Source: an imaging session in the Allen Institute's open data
# A motor cortex neuron that fires late, in a circuit that carries on without it

For 27 minutes, one neuron in a mouse's motor cortex controlled the animal's access to water. It was a follower in its own circuit. Its bursts came at the end of a build-up that other cells had begun a second or more earlier, and it joined only about half of the circuit's active episodes.

An accident of the session shows how little the circuit needed it. The neuron's resting glow made the water spout creep forward, and 29 of the 107 rewards arrived with no burst from the cell that was supposed to earn them. The surrounding cells were about as active before those rewards as before the others. The neuron did burst more in mid-session, but the mouse's rising success owed much to a drift in resting brightness.

## The system and the experiment

Layer 2/3 of motor cortex is a recurrent network that combines sensory and frontal input and feeds the deeper layers that command movement. A brain–computer interface lets an experimenter tie reward to one cell in this network, the conditioned neuron, and ask how the rest finds a way to drive it. Other work with this task found that mice raise the chosen cell's activity within tens of trials, that few other cells change as much, and that local connections change most in cells active before the trial starts (Daie and colleagues, 2026, bioRxiv preprint).

Here a nine-month-old female mouse was imaged 150 µm deep in primary motor cortex, in upper layer 2/3, at 58 frames per second. She carried the Ai230 transgene, which supplies the calcium indicator XCaMP-G. The records do not say which cell classes expressed it, or how much training she had had. The experimenter picked 26 cells: the conditioned neuron and 25 others in the same field, called neighbours below. They were watched for 103 seconds before the task and then through 147 trials.

Each trial began with a tone. The brighter the conditioned neuron was above a fixed threshold, the faster a spout moved towards the mouth. Covering 7 mm within 10 seconds was a hit, and a lick then released water. After a pause of at least three seconds the spout withdrew. The command to the spout followed the neuron's signal closely, apart from brief stalls filling about a tenth of the time.

Signal sizes below are percentages of a cell's resting fluorescence. All measurements come from this one session.

## 1. Rare bursts were one of two ways to win

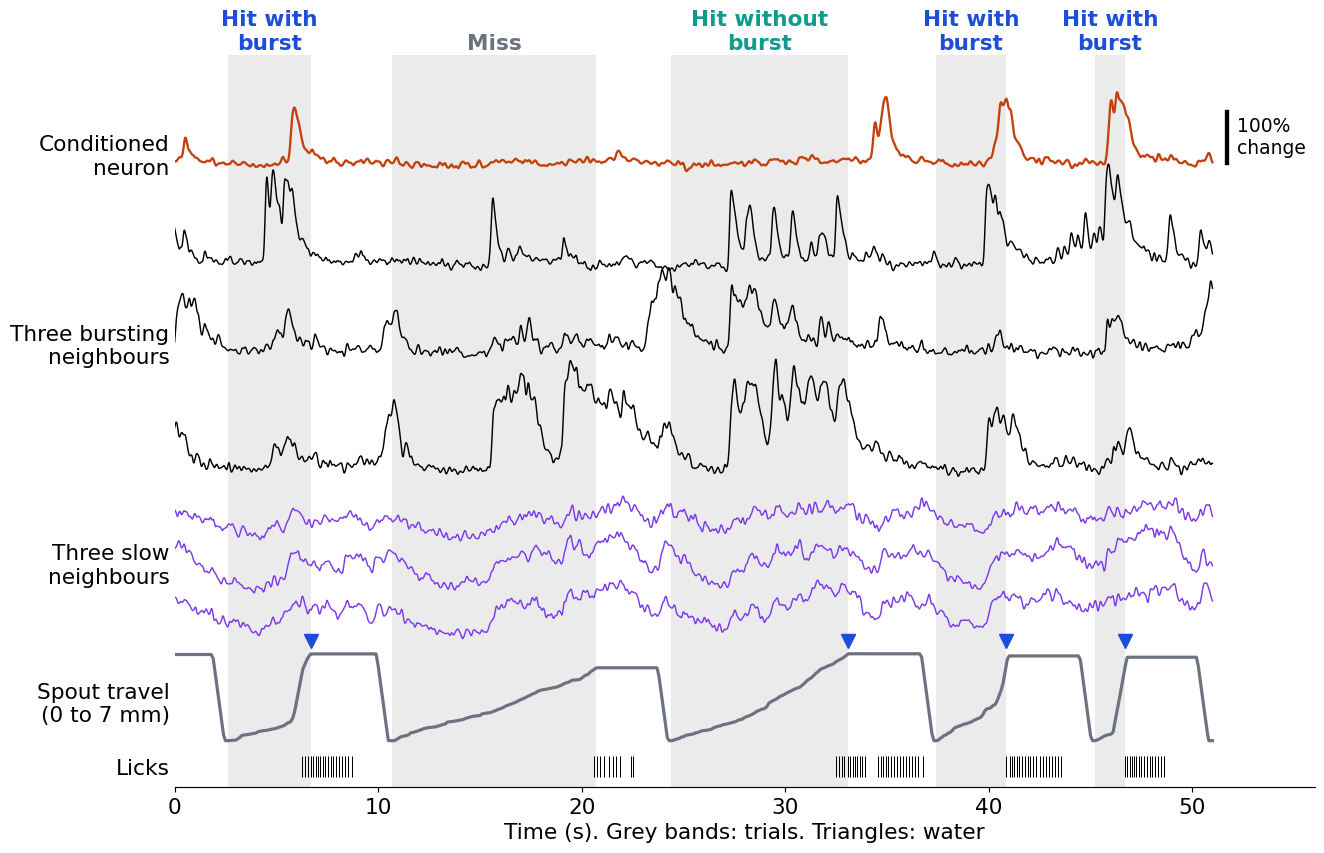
The conditioned neuron was quiet most of the time. It produced 122 bursts, meaning calcium events at least 50% above rest, or 4.5 per minute. A typical burst doubled its fluorescence and lasted one second, and together they filled 8% of the session. Their spacing was about as irregular as that of random events. The neighbours ranged from eight cells with less than one such event a minute to one with 18.

A burst nearly guaranteed water. Of 84 trials containing one, 78 were hits, and the reward followed burst onset by a median of 0.8 seconds. Most bursts came ahead of contact with the spout: only 19 of the 88 that began within trials had a lick in the preceding second.

Yet bursts supplied only a third of the spout's total travel. The threshold lay close to the cell's resting brightness, so noise, background light and any small events kept nudging the spout forward, and nothing pushed it back. This creep won 29 of the 63 trials with no burst, as in the middle trial of the figure. Such hits took a median of 8.1 seconds, against 4.7 with a burst. Even when events as small as 30% count as bursts, 17 hits had none.

## 2. The conditioned neuron fires at the end of a build-up

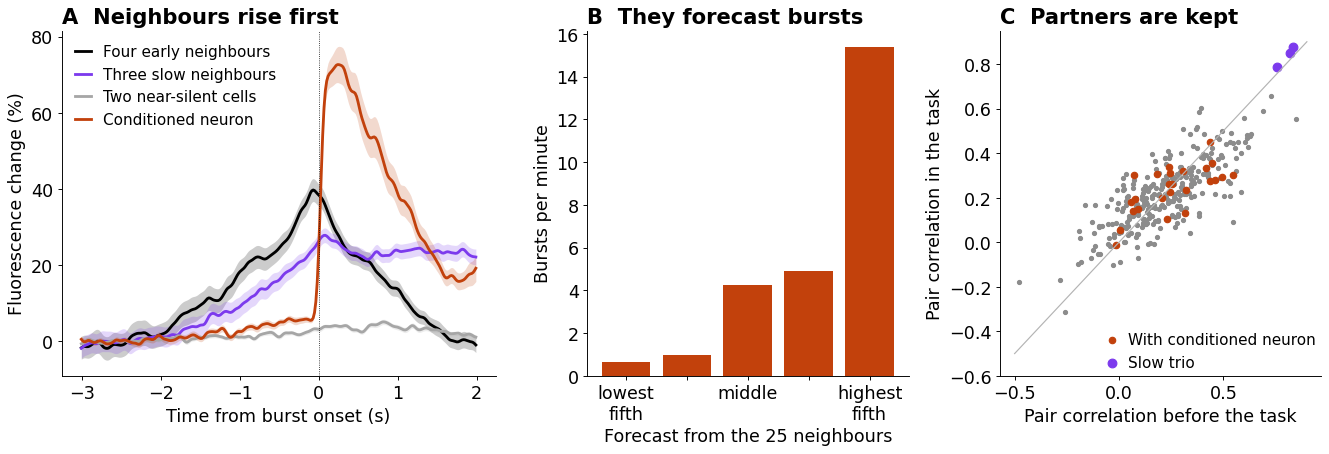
Twenty of the 25 neighbours were already brightening before the conditioned neuron began a burst. Their average started to climb nearly two seconds ahead, and nine strongly active cells were halfway to their peak 0.3 to 1.3 seconds before burst onset (panel A). The smooth ramp is partly a product of averaging. On single trials, the bursting neighbours fired in separate volleys, and the conditioned neuron joined some and skipped others.

The order was not symmetric. The four most frequently bursting neighbours, called the early cells here, tended to open these episodes. Just before their own isolated bursts, the rest of the population had changed by only −6% to +3%. Before the conditioned neuron's bursts it had risen by 11%. Four other bursting cells came about as late, after rises of 9% to 12%.

The neighbours could therefore forecast the neuron. In held-out trials, their activity a quarter of a second earlier separated moments when it burst 0.7 times a minute from moments when it burst 15 times a minute (panel B). On a scale where 0.5 is chance and 1 is perfect, they scored 0.78, against 0.62 for spout position, elapsed time and licking together. Their score fell to 0.64 one second ahead and was near chance at two seconds. The relation was permissive: of 133 peaks in the neighbours' joint activity, 55% had a burst within 1.5 seconds, against 19% by chance.

Simple artefacts explain little of this. The build-up was just as large (14%) before 47 bursts that came with the spout still distant, and nearly absent at burst-free moments matched for spout position and time. Subtracting the glow seen in two near-silent cells reduced it from 11% to 8%, and allowing for coarsely measured brain motion barely changed it.

The probable mechanism is a cell with a high threshold, which bursts only once shared excitation has accumulated. The early cells need not connect to it, because a common input could recruit easily excited cells first. That input may accompany a movement or a rise in arousal. Uninstructed movements shape activity across much of the mouse brain (Wang and colleagues, 2025, Nature Neuroscience), and body movement, pupil size and licks that missed the spout were unavailable here.

## 3. The partnerships were there before the task

Cells that fluctuated together before the first trial did so during the task (panel C above). Across all 325 pairs, the two patterns of correlation agreed at 0.79. An equally short stretch of the task agreed with the rest of the task at 0.80, so starting the task changed the pattern no more than ordinary variation did. The typical pair's correlation also held steady, at 0.22 before and 0.21 during.

The conditioned neuron kept its company too. The pattern of neighbours active with its spontaneous bursts resembled the pattern with its task bursts (correlation 0.68). Timing may have differed: the advance build-up was only 4% before the task. With just seven isolated bursts from that period, the difference is not reliable.

The task thus seems to have drawn on an existing pattern of joint activity, presumably set by standing connections and shared inputs. Changes at a few synapses would be invisible in so small a sample.

## 4. Three slow cells move almost as one

Three neighbours behaved unlike the bursting cells. They swelled and sank continuously, with fluctuations lasting a little over two seconds, against 0.9 seconds for the conditioned neuron. They were also the most tightly coupled cells in the task, with correlations of 0.79 to 0.87, and had been nearly as tight beforehand (0.76 to 0.83). Their frame-to-frame noise was independent, so they were not one cell outlined three times. Allowing for the background shared with quiet cells left their correlations at 0.75 or more.

This trio rose as the spout approached. On trials without a burst, it stood 16% above rest while the spout was in its first 2 mm and 48% above rest once it had passed 5 mm. Nearness alone was not enough: on seven such trials with no licks, it reached only 21%. Nor was water needed. On 11 misses in which the mouse licked a dry spout, the trio averaged 49% in the two seconds after the trial, close to its 51% after real rewards. On the other misses it averaged 19%.

The trio swung nearly as widely before the task, so it seems to report the mouse's own state, such as arousal or mouth movement, more than the spout's position. My guess is that these are inhibitory interneurons. Cells that fire continuously and pool input from many local neurons would give such smooth, nearly identical signals. No marker confirms this, and three outlines dominated by the same active surrounding fibres could look similar.

## 5. The circuit reaches the same level with or without the burst

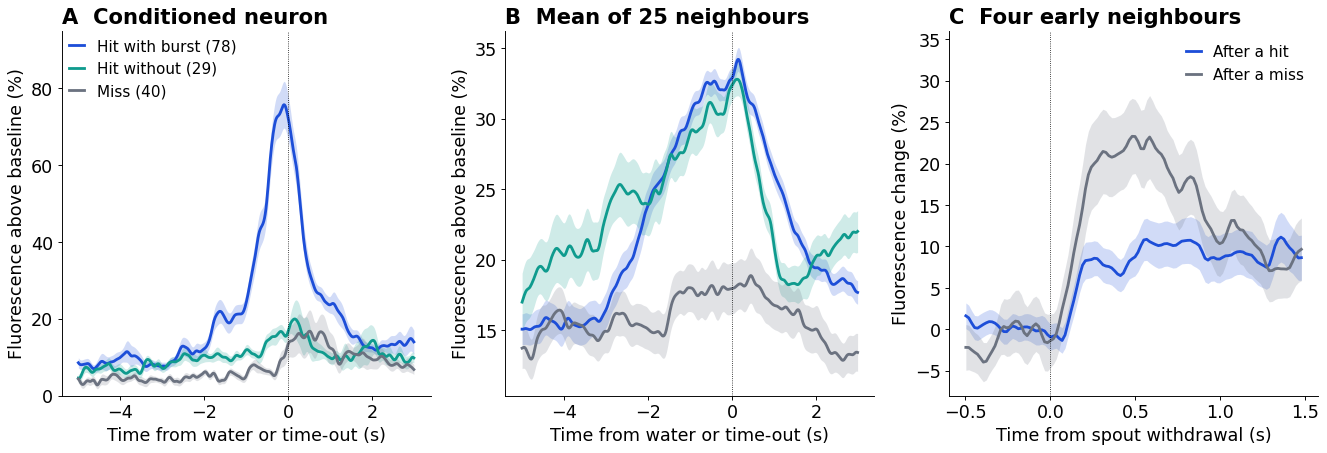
The hits won by creep make a natural experiment: the spout arrives and the mouse drinks, but the conditioned neuron does not burst. In the last second before water, that neuron stood 54% above baseline on hits with a burst and 13% on hits without (panel A). Its neighbours averaged 32% and 30%, compared with 18% at the end of misses (panel B). Seventeen of the 25 were reliably raised before the burst-free rewards.

The match was not exact. Two of the early cells were only about half as active before burst-free rewards, and for one of them the gap remained after allowing for trial length. That cell may belong to a smaller group that tips the conditioned neuron into firing. There is also some selection at work, since a lively network brightens the background and so helps the spout to creep. Still, the broad rise before reward does not need the conditioned neuron's burst.

Around the reward, the cells peaked in an order that repeated across alternate trials (rank correlation 0.78). The early cells peaked 1.5 to 0.5 seconds before water, the conditioned neuron 0.1 seconds before, and the slow trio 0.3 to 0.5 seconds after. Then the circuit quietened: 17 neighbours fell within two seconds and only two rose. The early cells dropped from 54% to 19% above rest, although the tongue was now busy. They also dropped, from 50% to 24%, on 18 misses when the spout stopped within 2 mm of its goal. Their activity seems to end with the approach, whether or not water follows.

The approach may also feed back on the conditioned neuron. Its burst rate climbed from 3.5 per minute in the spout's first 2 mm to 9.1 beyond 4 mm. This dependence roughly halved once the neighbours' activity was taken into account. A plausible loop is that the nearing spout rouses the network, the network recruits the neuron, and the neuron brings the spout home. An already roused mouse could also produce both the faster creep and the burst.

## 6. The early cells answer the spout's withdrawal, more so after a miss

The tone that opened each trial, at 300 Hz low for mouse hearing, produced no detectable response in any of the 26 cells. The withdrawal of the spout, 0.4 to 0.8 seconds earlier, did. Six neighbours responded, and the four largest responses belonged to the four early cells. The strongest began about 0.1 seconds after the withdrawal command and peaked at about 0.2 seconds. The conditioned neuron did not respond. Activity that looks like preparation for the next trial was therefore, at least in part, a reaction to the apparatus moving. Its tail could have hidden a weak response to the tone.

The previous outcome changed this reaction. The early cells rose by 17% after a miss and 7% after a hit (panel C above), even though the spout had less far to go back after a miss. They started from similar levels, and the difference survived allowance for spout position and time since the last lick. The evidence is moderate (p about 0.02) and comes mostly from the first half of the session. Withdrawal also waited for the conditioned neuron to be quiet after hits but not after misses, which may contribute.

Sound or whisker contact from the moving spout probably triggers the response, directly or through a quick movement, and recent drinking may damp it. The effect did not detectably carry over to the conditioned neuron. At the same stage of the session, its burst rate after a hit was 0.9 times that after a miss, with a wide plausible range of 0.5 to 1.7.

## 7. Bursts became more frequent, but only regained their earlier rate

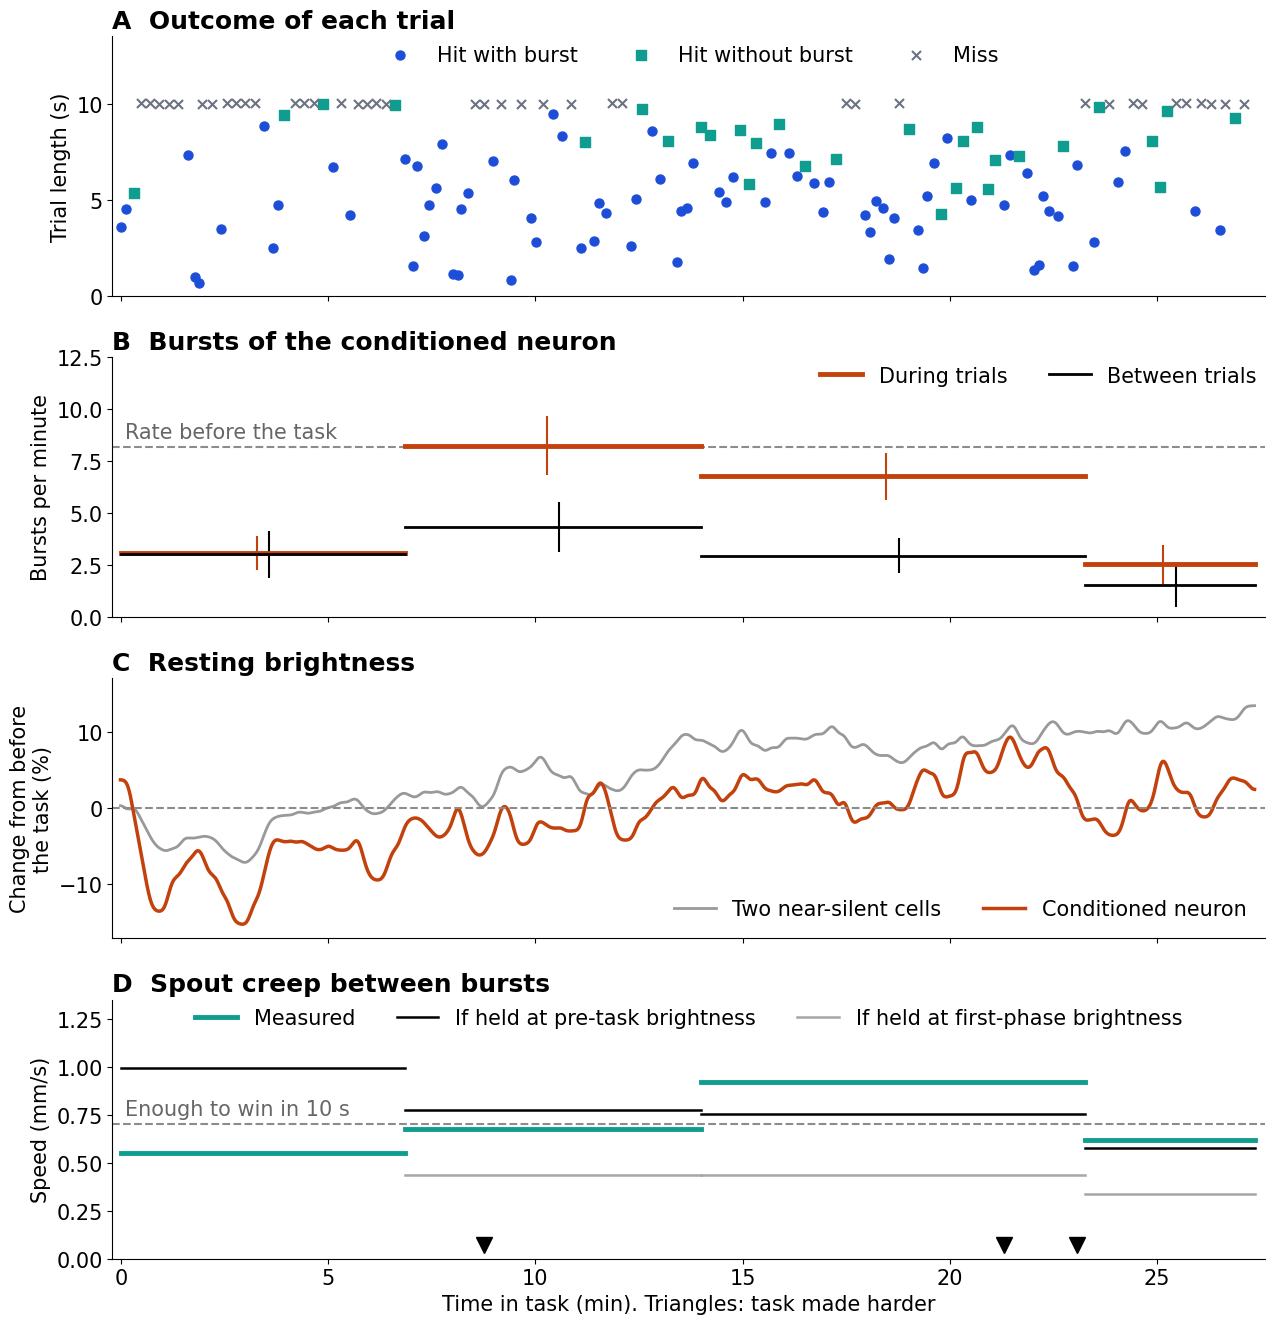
The session fell into four phases, with boundaries judged by eye. The mouse won 44% of trials in the first seven minutes, 80% in the next seven, 94% from minute 14 to minute 23, and 50% at the end. Meanwhile the experimenter made the task harder three times, cutting the spout's speed for a given signal to 70%, 64% and finally 54% of its starting value.

The first improvement was partly neural. Within trials, the conditioned neuron went from 3.1 to 8.3 bursts per minute, and between trials only from 3.0 to 4.3 (panel B). The rise was still about twofold at matched spout positions and times in the trial, and it holds when the session is simply cut into equal quarters (p = 0.009).

The network changed much less. Its active episodes went from 4.7 to 5.3 per minute, a difference within chance. The neuron joined more of them, 71% against 37%, and at the same level of neighbour activity it burst nearly three times as often. Only one of 17 regularly active neighbours multiplied its burst rate more, although five raised their average activity as much, relative to their own variability.

This resembles the rapid learning reported for the task. But before the task, with nothing to gain, the neuron had burst 8.2 times a minute, and its best phase merely matched that. That estimate rests on 14 events, in a cell perhaps picked for being active.

The neuron seems to have become easier to recruit into an existing network state. Whether that took synaptic change, input from unrecorded cells or only renewed engagement cannot be told from this session.

## 8. The rise in success leaned on drift

Before the task, the conditioned neuron's resting brightness lay within about 1% of the threshold. It fell once trials began and averaged 7% lower in the first phase. It then rose by 11%, to stand 3% above its pre-task level in the third phase (panel C).

Because the threshold was fixed, these small changes had a large effect. From the first phase to the third, creep between bursts sped up from 0.55 to 0.90 mm per second, past the 0.70 needed to win on creep alone (panel D). The mouse won 4 of 20 burst-free trials in the first phase and 17 of 20 in the third. Success peaked there although bursts had eased to 6.6 per minute within trials and the task was harder.

Had the neuron stayed as dim as in the first phase, with its activity unchanged, an estimated 27 of the 29 burst-free hits would have timed out. Had it kept its pre-task brightness, only about ten would have, and the mouse would have won over 90% of first-phase trials. What looks like a learning curve was in large part recovery from an early dimming.

The drift was not particular to the conditioned neuron. Twenty-three of the 26 cells dimmed in the first phase, and the two near-silent cells then brightened by 9% and 12%, while the tissue shifted sideways by about two micrometres. An optical cause is likely, though changes in background activity or blood volume could contribute. Blood vessels are known to alter two-photon signals (Yogesh and colleagues, 2025, eLife).

After the last increase in difficulty, creep fell to 0.62 mm per second and was usually no longer enough. The neuron dropped to 2.5 bursts per minute within trials, and the network's episodes thinned to 3.4 per minute. Satiety or fatigue after nearly a hundred rewards is a reasonable guess, although the mouse still collected every reward that reached her and the tissue was shifting further.

## What the session suggests

In this patch of cortex, the cell that controlled reward was a late and optional participant in a pattern that existed before the task. A few easily recruited cells opened each episode, a slow group swelled as the mouse went for the spout, and activity subsided once the spout stopped. When the neuron's output rose, it was mainly by joining more of these episodes. If that arrangement is general, an animal could drive a chosen neuron without building a new pattern, by changing how readily that cell joins an existing one.

